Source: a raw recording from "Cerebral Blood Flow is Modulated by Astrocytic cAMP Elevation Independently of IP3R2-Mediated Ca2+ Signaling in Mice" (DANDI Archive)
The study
Astrocytes wrap the brain's blood vessels. The authors ask whether raising astrocyte cAMP changes vessel diameter, and whether calcium release through the IP3 receptor type 2 is needed. They express bPAC, a bacterial enzyme that makes cAMP under blue light, in mouse cortical astrocytes by AAV.

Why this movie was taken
It is one of many recordings, awake or anaesthetised, with control mice for comparison; it was not chosen for what it shows. A male bPAC mouse, 10 weeks, awake, is filmed from above over somatosensory cortex with a one-photon macroscope. Left: fluorescence of a red astrocyte calcium indicator (brighter when calcium rises); vessels are dark, single cells are not resolved. Right: smoothed change from the first 14 s (mid-grey none, white brighter, black dimmer; -38.5% to +38.5%). Blue light is on from 14.2 to 15.2 s; the even flash then is light leaking into the camera. The clip runs 0 to 89.4 s, 150 frames, each averaging 3 raw frames (5 Hz), cut from a longer recording. Blood volume, movement and bleaching also alter brightness; motion and bleaching are uncorrected. Scale not recorded.

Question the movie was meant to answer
Does the astrocyte calcium signal, or the appearance of the vessels, change after the blue-light pulse, and if so when and where?

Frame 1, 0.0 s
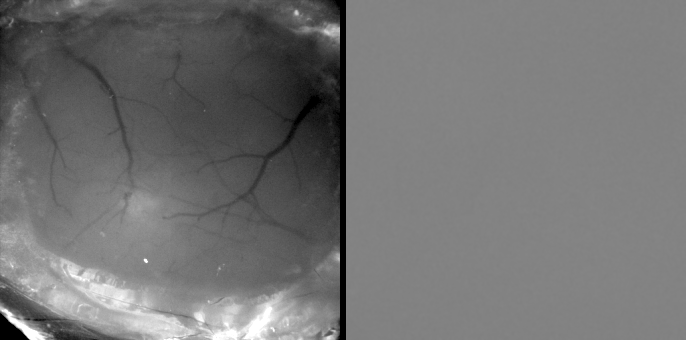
Astrocytes fill this patch of awake mouse somatosensory cortex, and their endfeet wrap the vessels that dive into it, placing them between neurons and blood supply. Their pooled calcium indicator gives the diffuse glow. Branching surface vessels cross it as dark lines because blood carries no indicator and haemoglobin absorbs light; arteries and veins cannot be told apart securely here. The brighter patch near the end of one long vessel probably reflects denser indicator expression or less overlying absorption, since resting brightness alone does not measure calcium.

In other work, noradrenaline and other transmitters raise astrocyte calcium largely through Gq receptors, IP3 and release from the endoplasmic reticulum via IP3R2, whereas Gs receptors raise cAMP. Here bPAC will bypass the receptors and make cAMP directly inside astrocytes. The experiment asks whether that second messenger engages calcium release, and whether vessel smooth muscle then relaxes or constricts.

For now bPAC has not been driven by the pulse, and the astrocytes sit at their resting level: the change map is almost uniformly near zero, with no local calcium event standing out. The vessel trees are sharply outlined, giving a reference for later changes in calibre or blood volume.

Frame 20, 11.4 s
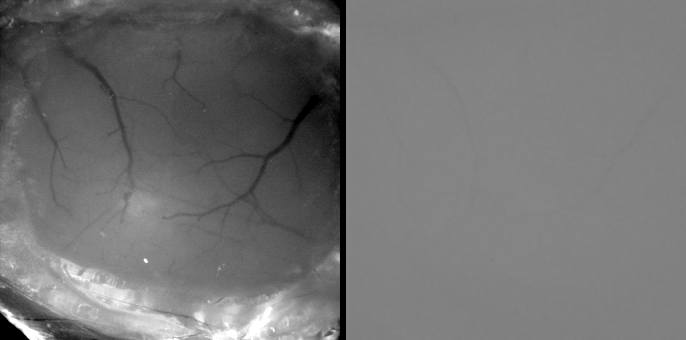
Astrocytes across the window may have a small spontaneous calcium rise well before the pulse. After a slight downward drift to 7.8 s, the cortex gains nearly 5% by 10.2 s and has lost about two fifths of that by 11.4 s. The non-neural rim gains only about a third to a half as much, so an even illumination change is not the whole cause, though less blood absorbing the light could also unmask fluorescence. In awake mice, arousal with noradrenaline commonly raises astrocyte calcium.

The main vessels swing with the tissue. The long vessel and the branching tree first turn very faintly brighter than the tissue near 9 s, then by 11.4 s dim by about 0.6% relative to it. Slightly less and then slightly more blood in them would do this. No sideways shift of the brain accompanies the swing, although a focus change could contribute.

Because blue light has not yet come on, neither change can be a response to the pulse. Later tissue and vessel changes must be judged against spontaneous fluctuations of this size.

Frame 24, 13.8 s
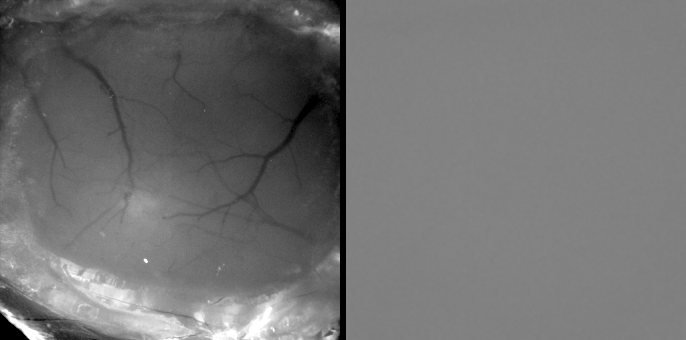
The vessels and the cortex settle back to their average baseline appearance. The faint dimming along the long vessel and the branching tree is more than halved by 12.0 s, returns weakly at 13.2 s and is absent by 13.8 s, while the cortex loses most of what remained of its spontaneous brightening. The whole swing, from slightly brighter to slightly darker vessels and back, took about five seconds, so it was a brief filling change and too weak to count as a sustained dilation. Slow vasomotion, which in other work cycles at about 0.1 Hz as arteriolar smooth muscle contracts and relaxes, could contribute. The single steps are faster than that, so a pressure-driven change in blood content or a focus change is at least as likely; the brain does not shift sideways.

The astrocytes show no new calcium event, with the parenchyma evenly within about 1.5% of baseline. These frames are part of the reference average, so this shows stability rather than an absolute calcium level. With the pulse due at 14.2 s, bPAC has not yet been driven by it, and the tissue enters stimulation without a visible calcium or vascular trend under way.

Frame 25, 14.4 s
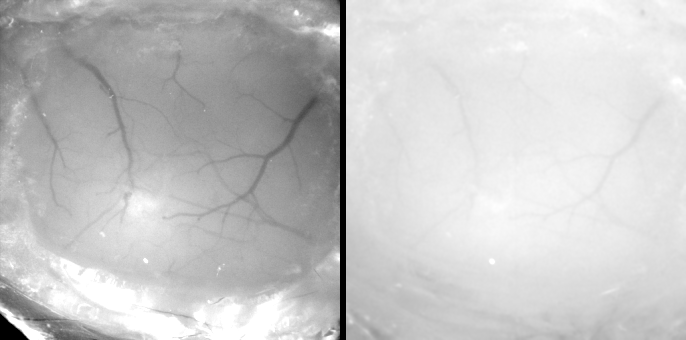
Blue light has now reached the astrocytes, so bPAC should be starting to make cAMP. Its flavin-binding domain absorbs the light and switches on the attached cyclase, which converts ATP to cAMP. In other work the enzyme switches on within a second and stays active for several to tens of seconds in the dark, so cAMP should outlast this brief pulse and could act through PKA or Epac.

None of that chemistry is visible yet. The whole field brightens at once, including the non-neural rim of the window, which astrocyte calcium cannot explain; this is the expected leak of stimulation light, and it hides any calcium change beneath it.

The vessels brighten less than the parenchyma, most clearly along the large branching tree. Haemoglobin absorbs blue light strongly, so blood probably returns less of the leaked light; this is not evidence of dilation. Astrocyte and vessel responses can be judged only after the pulse ends.

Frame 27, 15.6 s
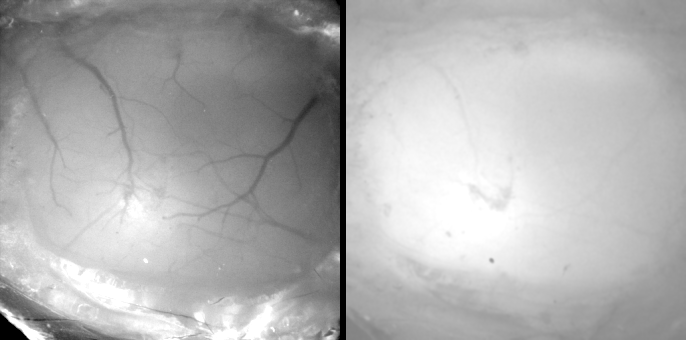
Astrocytes across the cortex now appear to have raised their calcium. The pulse is over, yet the tissue beside the long vessel stays about 35% above baseline while the non-neural rim falls back to roughly 7 to 15%, so leaked light no longer explains the signal. The rise was already under way by 15.0 s: as the leak weakened and the rim dimmed, tissue around the indicator-bright patch and the long vessel gained about another 4 points. The response is weaker, about 20%, near the large branching tree. That gradient may reflect bPAC expression, indicator expression or light dose.

New cAMP may be promoting calcium release, possibly through IP3R2, but the movie cannot show the route. Light-evoked arousal with noradrenaline is an alternative, and some red calcium indicators brighten directly under blue light (PMC3586699). An awake control mouse of the same study was already back at its pre-pulse level at this time, which counts against both, although it is one animal.

A V-shaped area beside the patch brightens about 6 points less than its surroundings. It did not stand out in the leaked light and is not darker at rest, so a locally weaker indicator response is likelier than overlying blood. The main vessels show no clear calibre change yet.

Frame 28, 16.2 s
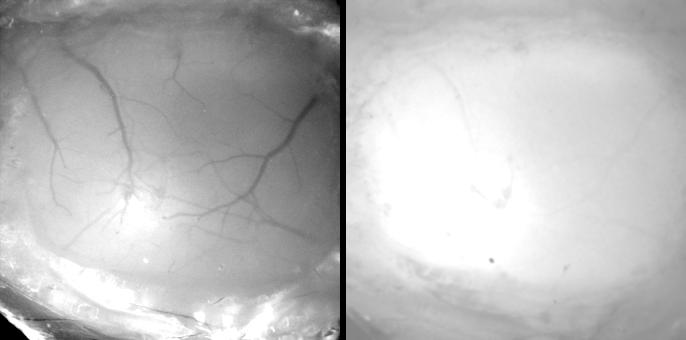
Astrocyte calcium is at or near its maximum about a second after the light went off. The cortex beside the long vessel reaches about 40% above baseline, past the +38.5% display ceiling, while the non-neural rim stays at about 10 to 19%. The last step up, roughly 5 points since 15.6 s, is shared by the rim, which gains 3 to 5 points, so most of it is probably a field-wide component such as movement, blood content or scattered light. Calcium is better described as holding a plateau than as still climbing. A high signal in the dark nevertheless argues against leaked light, and fits a bPAC effect that outlasts the pulse: in neurons, cAMP-gated current after a brief flash halved only over about 10 s (PMC8522238).

The saturated area grows outward from the indicator-bright patch, but this need not be a wave passing between astrocytes: cells rising together to different levels would cross the ceiling in the same order. The V-shaped area seems to fill in only because its surroundings have hit the ceiling; its response is still about 6 points weaker.

The long vessel and branching tree remain faint lines of smaller increase, without clear widening or narrowing. Calcium is therefore changing before any vessel response is visible.

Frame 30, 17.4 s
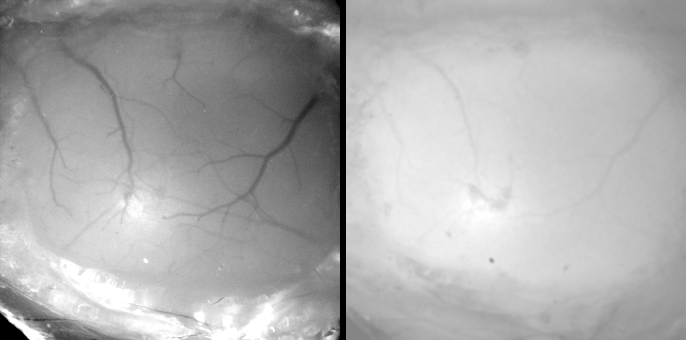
Astrocyte calcium has passed its peak within about a second after the pulse and is now falling, though it remains well above baseline across the cortex. The area above the display ceiling shrinks by 16.8 s and is reduced to a small area beside the V-shaped patch by 17.4 s. In other work, pumps return calcium to the endoplasmic reticulum or export it, and IP3 receptor release is self-limiting. bPAC activity probably outlasts this peak, so sustained cAMP need not sustain calcium at its maximum.

The long vessel and branching tree now stand out more strongly as lines of smaller increase. The tree was already mostly below the ceiling, so lost saturation alone does not explain its growing contrast; early dilation or added blood is possible, but the raw vessels show no widening. Extra blood could also dim the parenchyma and exaggerate the calcium decline.

The V-shaped area re-emerges in the change map as its surroundings drop below the ceiling. It is falling with them while keeping a weaker response, as expected of a fixed local difference rather than a late response.

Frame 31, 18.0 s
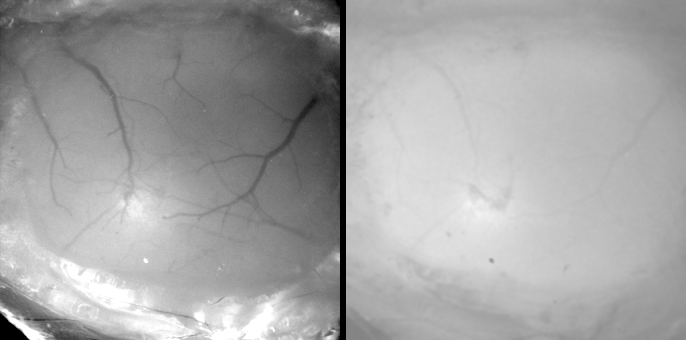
Astrocyte calcium continues to fall across the whole cortex, with only the area beside the V-shaped patch still near the display ceiling. Tissue far from the patch dims together with tissue near it and no front crosses the field, so the astrocytes are probably each clearing calcium after a shared trigger rather than passing a wave along. Astrocyte calcium often decays over many seconds in other work, so this quick, synchronous drop may also include added blood shading the tissue or fading of a light-induced change in the indicator.

The long vessel and branching tree fade in the change map as the parenchymal signal falls. This weakens my earlier suggestion of early dilation, which should keep the lines dark or deepen them; much of their contrast may simply reflect blood lacking indicator. The raw vessels show no clear calibre change.

The V-shaped area keeps its outline, consistent with a fixed local difference in expression or overlying blood.

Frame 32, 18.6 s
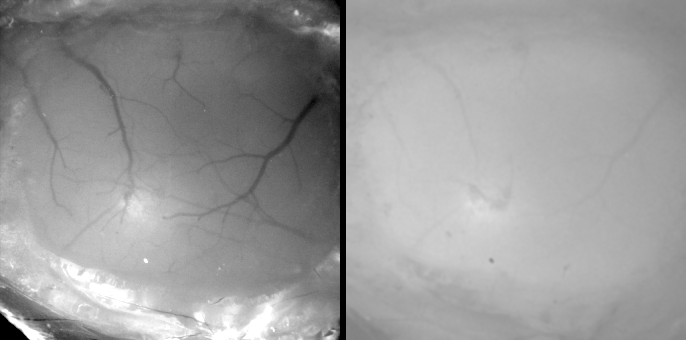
The astrocytes are still losing their calcium signal, and the fall continues at a similar pace across the cortex. Brightness between the vessels drops by roughly a fifth of its remaining increase in 0.6 s, yet stays well above baseline. The tissue by the branching tree is lower than the side around the long vessel, about 13% against 21%, so the gradient seen during the rise persists. Uniform clearance by pumps after a shared release is the simplest reading, but increasing blood absorption could add to the dimming.

The vessels give little support for that yet: the long vessel and branching tree remain faint lines of smaller increase, without deepening, and their raw outlines show no clear change in calibre.

The V-shaped area dims with its surroundings, and its response stays close to a tenth to a seventh weaker than theirs. A nearly constant ratio fits locally weaker indicator response, or extra light there that does not report calcium, better than a changing blood layer, although its arms run into thin, vessel-like lines.

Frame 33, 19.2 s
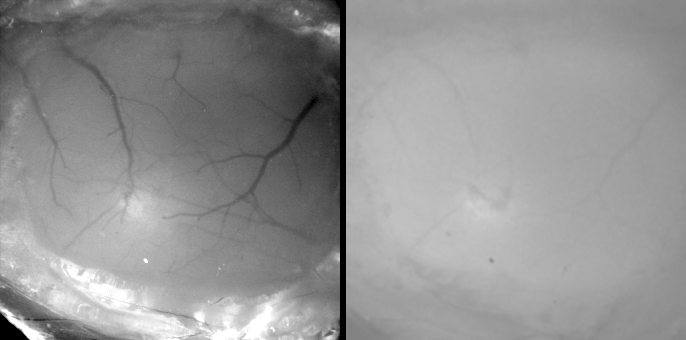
Astrocyte calcium keeps falling at about the same proportional rate: the tissue between the vessels again loses roughly a fifth of its remaining increase in 0.6 s, yet stays clearly above baseline. The loss has begun to slow, from about 5 to under 4 points per 0.6 s, as expected if pumps clear calcium in proportion to what is left. Two such steps cannot establish first-order decay, and indicator unbinding or a fading direct light effect could give a similar curve. If bPAC is still making cAMP, as its known kinetics suggest, cAMP is not holding calcium at its peak.

Cortex is now only modestly brighter than the non-neural rim, which is itself still 5 to 10% above baseline, so scattered fluorescence or another field-wide component probably contributes to what remains.

The thin vessel running from the patch toward the window edge keeps its contrast while the surrounding signal falls, and the branching tree remains faintly traced. A little added blood could do this, but the raw outlines show no clear widening, so dilation is not established.

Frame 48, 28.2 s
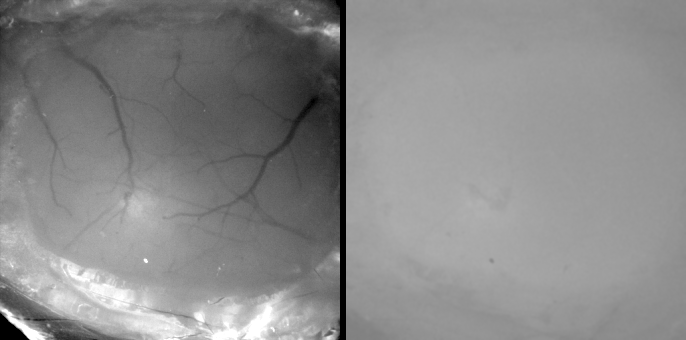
The astrocytes have moved from fast calcium decay into a plateau. The fall stops at about 20 s with the cortex beside the long vessel still about 15% above baseline. It brightens again to nearly 18% at 22.8 s and holds 13 to 16% until about 27.6 s. Lingering cAMP could sustain low-level calcium release or entry; in neurons the cAMP signal from bPAC halves over about 10 s (PMC8522238). Slow indicator recovery is also possible. The non-neural rim rises and falls with the cortex in these bumps and in the last dip, so they are partly not calcium.

The vessels lose their dark traces by about 22 s, including the thin one, which argues against sustained dilation. The long vessel and its neighbour nearer the window edge, and more weakly the branching tree, turn faintly brighter than the tissue near 22.5 s and again from 24.0 to 27.6 s, and this is mostly gone by 28.2 s. The long vessel is then about 2 to 3% narrower than near 20 s, when the tissue was similarly bright, so slight constriction with less blood is plausible. A small sideways shift at 24.6 s and a possible focus change leave movement open.

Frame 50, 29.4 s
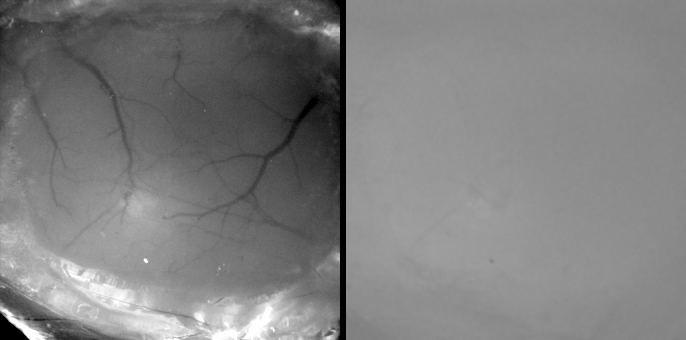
The cortex moves closer to its pre-pulse brightness, but astrocytes clearing calcium are probably not the whole reason. The tissue between the vessels loses a large share of its small remaining increase in about a second, after holding a plateau for several seconds, and the non-neural rim falls with it. A component shared with the rim, such as movement, focus or illumination, must contribute. Calcium may still be slightly raised around the patch, where the tissue remains above baseline.

The thin vessel running from the patch toward the window edge becomes a faint dark line again. Because the surrounding signal is falling, the contrast of blood lacking indicator should shrink, so this vessel may be widening slightly or holding more blood. The long vessel and branching tree do not clearly follow, so this looks local. A brief movement or spontaneous vasomotion could do the same, as before the pulse, and a cAMP-driven dilation would need to persist. The V-shaped area fades further.

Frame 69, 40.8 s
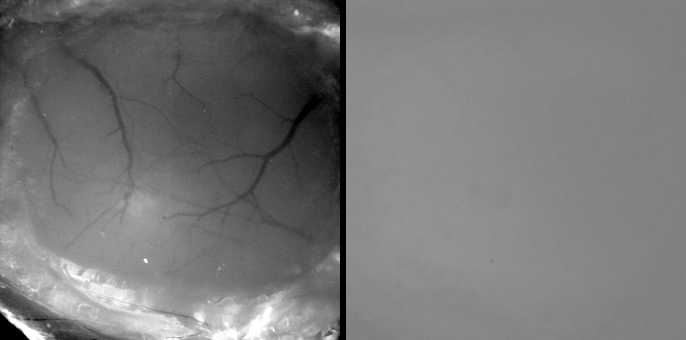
Astrocyte calcium has probably settled to a low tail, with no second large release visible. The tissue stays about 5 to 8% above its pre-pulse brightness on the side of the long vessel and 1 to 3% near the branching tree. It rises and falls by about 3 points, low at 31.2 s, higher at 36.0 and 39.0 s and low again at 40.8 s, with the non-neural rim following more weakly. A small calcium tail is possible, but slow indicator recovery or optical drift could leave the same offset. If cAMP is still raised, which is not measured here, it is not sustaining a large calcium signal.

The thin vessel's dark trace fades by 34.8 s and barely returns, so its possible widening was brief. A second fine vessel, arching past the end of the long vessel, becomes faintly darker than the tissue from about 31 s and stays so through 40.8 s; a little more blood in it would do this. The main vessels show no sustained widening or narrowing.

The V-shaped area stays darker than its surroundings by about one point, rising and falling with the tissue signal. That fits a fixed weaker response better than local blood or displacement.

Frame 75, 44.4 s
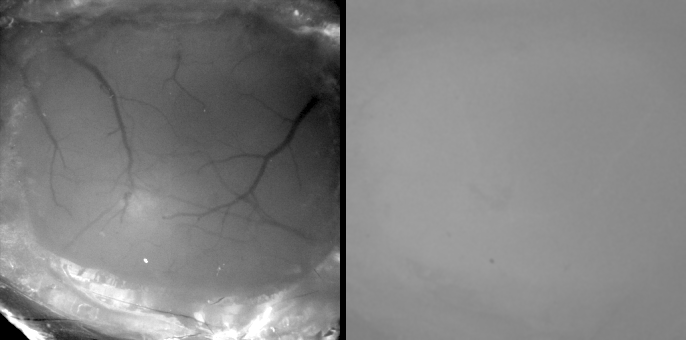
The cortex brightens again, slowly and by only a few percent, so the astrocytes may be having a small, gradual second calcium rise. The tissue between the vessels climbs fairly steadily from 42.0 s to 44.4 s, by nearly 4 points on the side of the long vessel and about 2.5 near the branching tree. The non-neural rim also brightens, by 1 to 2.5 points, so part of the change is field-wide and cannot be astrocyte calcium. Spontaneous arousal with noradrenaline could drive a calcium component, as could residual cAMP, but so slow and late a change cannot be tied to the pulse.

Less blood in the tissue would also unmask fluorescence. The branching tree, and more weakly the long vessel, turn faintly brighter than their surroundings in the last frame, which fits slight constriction or lower blood content, though the raw outlines show no clear narrowing.

The V-shaped area sharpens as its surroundings brighten, again showing its usual smaller share of the tissue signal.

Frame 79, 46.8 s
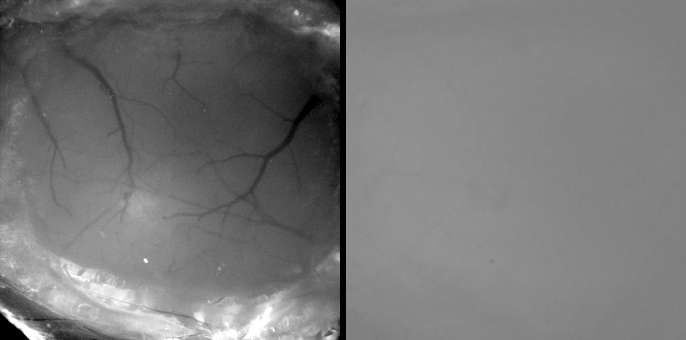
The small rise in astrocyte signal reverses: cortex between the vessels dims steadily from 45.0 s to 46.8 s and ends a few percent above baseline, still a little higher on the side of the long vessel. The non-neural rim dims about half as much, so an even illumination drift is not the whole cause. Astrocytes may be clearing a little calcium, but added blood absorbing the fluorescence is at least as likely.

The vessels support a blood contribution. As the tissue dims, the long vessel and the branching tree lose their bright traces and become marginally darker than the tissue, and the thin vessel from the patch toward the window edge emerges as a faint dark line at 46.2 s and weakens by 46.8 s. Slight dilation or filling would do this. The fine arching vessel nearby simply stays dark, as it has been since before this episode. Tissue dimming with thin-vessel darkening also occurred near 29 s, which fits spontaneous vasomotion or arousal better than a sustained cAMP-driven dilation, though a focus change remains possible. I therefore give the preceding "second calcium rise" less weight. The V-shaped area fades with its surroundings.

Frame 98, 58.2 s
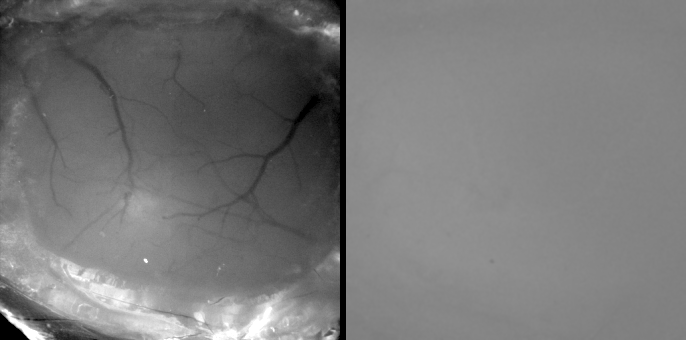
The astrocytes stay close to resting calcium, with no second large release up to 43 s after the pulse. Cortex between the vessels is about 3 to 6% above its pre-pulse brightness on the side of the long vessel and about 1% near the branching tree. It brightens a little around 50.4 s and dips by 52.8 s, within the fluctuations already seen. A small calcium tail, slow indicator recovery or optical drift could all leave this offset. If any cAMP remains, it is not driving a large calcium signal.

From about 53 s the long vessel and the branching tree both stay very faintly brighter than the tissue, by 0.3 to 0.4%. Slightly less blood in them could do this, but so could a slow focus drift. The fine arching vessel keeps a very faint dark trace throughout, unlike the straight thin vessel, and has now done so for more than 25 s; sideways displacement is too small to explain it, so a little more blood in it is likelier. So local and weak a trace, opposite to the main vessels, is poor evidence for cAMP-driven dilation. The V-shaped area remains barely visible.

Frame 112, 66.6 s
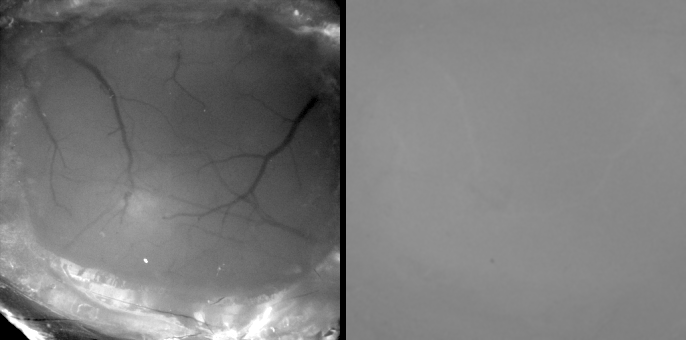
The main surface vessels probably hold slightly less blood or constrict slightly, while the astrocytes show no large new calcium release. The faint bright traces on both vessel trees strengthen gradually, reaching about 0.5% by 60 s, and are briefly stronger at 63.6 s and again at 66.6 s, without vanishing in between and with no obvious narrowing in the raw outlines. Cortex between the vessels brightens by about 2 points at the same two moments, as expected if less blood absorbs the fluorescence. The V-shaped area deepens by its usual share each time, so a small calcium contribution cannot be dismissed.

Both vessel trees change together, so a shared cause such as arousal, blood pressure or a focus change is likelier than local astrocyte signalling. The slow build-up with brief peaks on top does not resemble a regular 0.1 Hz vasomotion. Some 50 s after the pulse, this cannot be assigned to cAMP, but it argues against sustained dilation of the main vessels. The fine arching vessel keeps its dark trace while the large vessels brighten.

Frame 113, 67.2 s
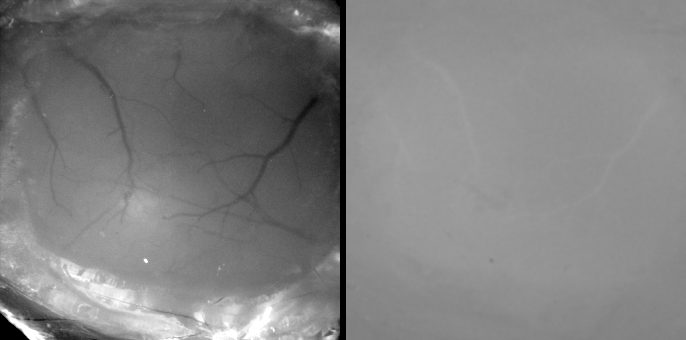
The surface vessels are probably constricting slightly or losing blood, and the change has strengthened within 0.6 s. The long vessel and the trunk of the branching tree now stand out clearly as bright lines, about 1.2% above the tissue, joined by the tree's lower and side branches and the vessel nearer the window edge. No paired dark edges or sideways shift appear, so sideways movement is a poor explanation, though a focus or pressure change could act this fast. The raw outlines show at most 1 to 2% narrowing, near the limit of detection.

The cortex also brightens by 2.5 to 3 points, almost evenly on both sides of the window, while the rim brightens by 1.3 to 2. Less blood would unmask fluorescence, but the V-shaped area re-emerges as a weaker responder, in the same proportion as during the light-evoked rise, so a small calcium rise is also plausible. Arousal or movement could produce both: in other work noradrenaline raises cortical astrocyte calcium through alpha-1 receptors (PMC6981284), and locomotion brings an early blood decrease in large cerebral veins (PMC11931294). This lies 52 s after the pulse, so it cannot be attributed to cAMP.

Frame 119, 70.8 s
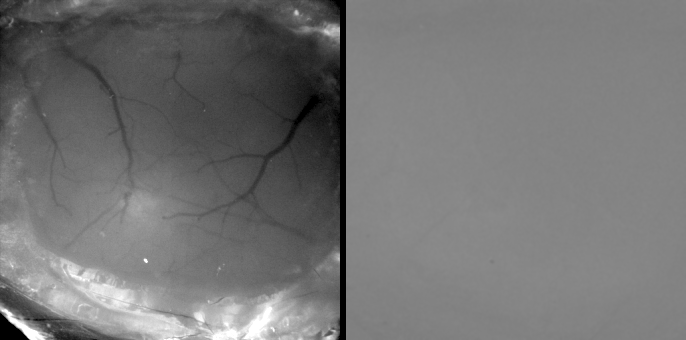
The vessels and astrocytes complete the largest late episode and return toward baseline, with the tissue lagging the vessels slightly. The bright traces are strongest at 67.2 to 67.8 s, have fallen to about their pre-episode level by 69.0 to 70.2 s and are weakest at 70.8 s, so the main vessels are probably refilling or relaxing from slight constriction. The cortex peaks at 67.8 s, nearly 10% above baseline beside the long vessel, is still about 7% up at 69.0 s and reaches 2% by 70.8 s, below its level before the episode. The V-shaped area fades in proportion. The non-neural rim follows about half as strongly.

Tissue that stays bright for about a second after the large vessels recover fits a modest astrocyte calcium rise and clearance, although capillary blood could lag and mimic it. As the cortex dims, the thin vessel from the patch toward the window edge again becomes faintly dark, as near 29 and 46 s. This recurring sequence fits spontaneous arousal with changing blood content better than a lasting cAMP effect; no sideways movement accompanies it, but a focus change could contribute.

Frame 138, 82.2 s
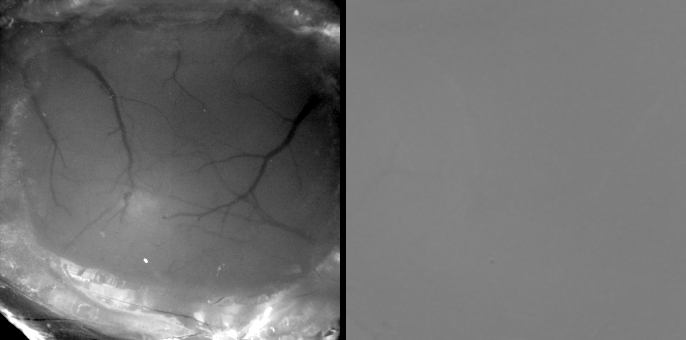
The main surface vessels again hold a little less blood or constrict slightly, while the astrocytes stay near resting calcium. The long vessel and the branching tree are faintly brighter than the tissue from 72.6 s, clearest around 74.4 s and again at 80.4 s, and weaker but still present at 82.2 s. So the recovery I described at 70.8 s was only a pause. The raw outlines show no consistent narrowing. The rapid return after 70.8 s and the fluctuations since make steady bleaching a poor sole explanation; arousal, blood pressure or small focus shifts remain possible.

Cortex between the vessels stays within about 1% of its pre-pulse brightness, apart from a 2% bump at 81.0 s in which the V-shaped area is faintly visible. Large-vessel changes can therefore occur without clear tissue brightening, which modestly supports an astrocyte calcium contribution near 67 s, although those traces were stronger. The fine arching vessel is again faintly dark. More than a minute after the pulse, there is neither sustained dilation of the main vessels nor renewed calcium release to attribute to cAMP.

